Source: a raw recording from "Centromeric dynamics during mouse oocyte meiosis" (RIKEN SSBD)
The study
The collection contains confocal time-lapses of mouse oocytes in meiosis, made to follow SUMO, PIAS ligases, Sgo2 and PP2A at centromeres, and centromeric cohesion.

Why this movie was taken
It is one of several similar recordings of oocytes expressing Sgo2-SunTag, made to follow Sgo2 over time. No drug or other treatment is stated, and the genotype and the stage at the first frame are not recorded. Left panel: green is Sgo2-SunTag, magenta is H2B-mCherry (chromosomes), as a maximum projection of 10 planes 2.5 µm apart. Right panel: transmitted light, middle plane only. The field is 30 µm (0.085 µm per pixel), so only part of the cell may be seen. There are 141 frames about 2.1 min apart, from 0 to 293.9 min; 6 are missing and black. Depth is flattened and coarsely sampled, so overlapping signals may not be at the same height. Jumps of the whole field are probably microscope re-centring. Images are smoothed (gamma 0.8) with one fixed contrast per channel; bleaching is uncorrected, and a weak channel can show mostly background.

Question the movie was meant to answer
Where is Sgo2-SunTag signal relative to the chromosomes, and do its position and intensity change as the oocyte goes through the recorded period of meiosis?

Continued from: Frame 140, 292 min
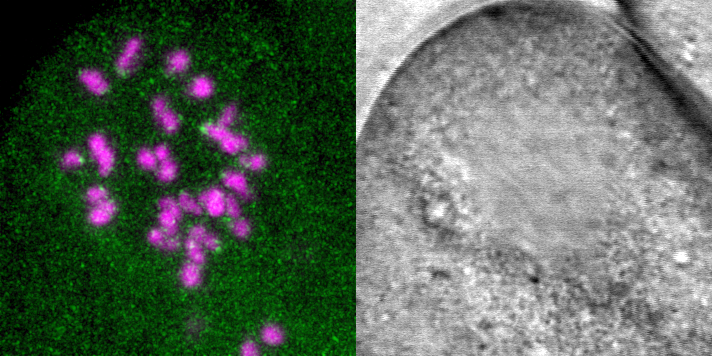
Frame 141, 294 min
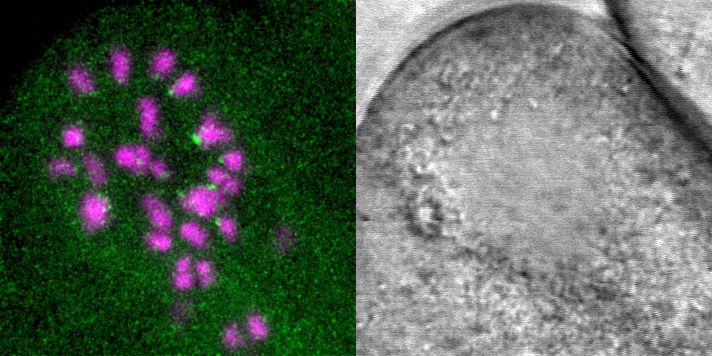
The chromosomes are partly ordered around the probable spindle as the recording ends, still without a metaphase II plate or synchronous anaphase II. H2B-mCherry bodies rim much of the organelle-poor zone, with several others inside it and a pair remaining well outside. The crowded cluster farther from the cortex resolves into more discrete bodies, through local movement or tilting.

Sgo2-SunTag marks the inward-facing ends or sides of at least five rim chromosomes, most sharply where a focus already stood at 292 min. This shared orientation suggests centromeres held toward spindle microtubules while arms point outward. The foci are only slightly brighter than two minutes ago, within their usual fluctuation, so new loading is not shown.

Across the movie, centromeric Sgo2 weakens around the probable anaphase I, returns from about 99 min, is strongest at about 136–175 min and then fades slowly without disappearing, whereas stable alignment never appears. Since chromosomes first loosened at 86–92 min, about 200 min have passed, nearly three times the congression time of the second division in other mouse oocytes (PMC6680117), if both sets entered it together. Whether sister chromatids are still joined remains undecided.

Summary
In mouse meiosis I, separase cuts arm cohesin to part homologs, while Sgo2, known from other work to recruit PP2A, protects centromeric cohesin so that sisters stay paired until meiosis II. Here about twenty compact H2B-mCherry bodies, probably bivalents on a plate seen nearly face-on, begin splitting at 8–10 min and become about thirty-five mostly bilobed bodies by 13 min. This is probably anaphase I. A cortical lobe grows to about 31 µm across by 23 min, one homolog set lies within its outline, and a boundary line appears behind it; completed cytokinesis is never seen. That set clumps by 48–55 min, shows no nucleus, and loosens from 86 to 105 min, probably into prometaphase II. A second set, across a cell boundary, enters view from about 122 min and is the one followed from 143 min. Which cell is the oocyte is unresolved. The second set scatters, forms three groups by 256 min, makes a transient belt at 267 min and partly rims the probable spindle at 294 min. No stable metaphase II plate or synchronous anaphase II appears.

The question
The movie answers this largely. Sgo2-SunTag lies in foci on or beside most chromosomes at 0–6 min, and later at rod ends and between adjoining bodies, as expected for telocentric centromeres (clearest at 136–187 min). No centromere marker confirms this. The strongest foci lose about half their contrast between 6 and 13 min while the cytoplasmic signal is steady, are no more than cytoplasmic speckle from 17 to about 92 min, and return at 99–126 min on the same set while its cytoplasmic signal barely changes. Weakening at anaphase I and reloading afterwards is the likely reading; in other oocytes endogenous Sgo2 is also displaced at exit from meiosis I and recruited again later (PMC12436617). Two sister recordings (L13, L17) show foci returning the same way as the clump opens, and L17 also shows them lost at anaphase; L16 is too noisy to judge. In between, coarse planes, crowding and a dimmer depth could hide retained protein. After about 175 min the strongest foci fade by nearly half by the end, although H2B and cytoplasmic signals do not fall, so part of the centromeric Sgo2 may be lost slowly. Frame-to-frame fluctuations, as at 4–6 min, do not show release.

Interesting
1. No stable plate forms within about 200 min of chromosome loosening, if both sets entered prometaphase II together, although congression in the second division normally takes about 70 min (PMC6680117). The three sister recordings also scatter their chromosomes with no lasting plate, so this is not an accident of one oocyte. Early sister separation, weak attachments, an abnormal spindle, the expressed reporter or imaging stress could cause it; the genotype is not recorded. I am confident of the absent plate, but not of its cause. Labelled microtubules, unimaged and reporter-free controls, and chromosome spreads would help.

2. Some Sgo2-bearing ends face the probable spindle while arms point outward (174, 271 and 294 min), suggesting that microtubules hold these centromeres, perhaps from one pole. Confidence is moderate. Kinetochore and microtubule labels with finer z-sampling, plus cold-stable fibre assays, could test it.

3. From about 143 min the second set shows roughly 25–30 or more bodies or lobes, many short and single, rather than twenty dyads, yet Sgo2 foci persist. Gathering beyond both spindle ends with returns to the middle is what single chromatids do after cohesion loss in other eggs (PMC9858517). If sisters have separated, Sgo2's presence does not guarantee cohesion: cohesin may have been lost while Sgo2 was absent after anaphase I, or PP2A recruitment may have failed. Confidence is low, because lobes of dyads could look similar. Spreads stained for centromeres, Rec8 and PP2A would distinguish these.

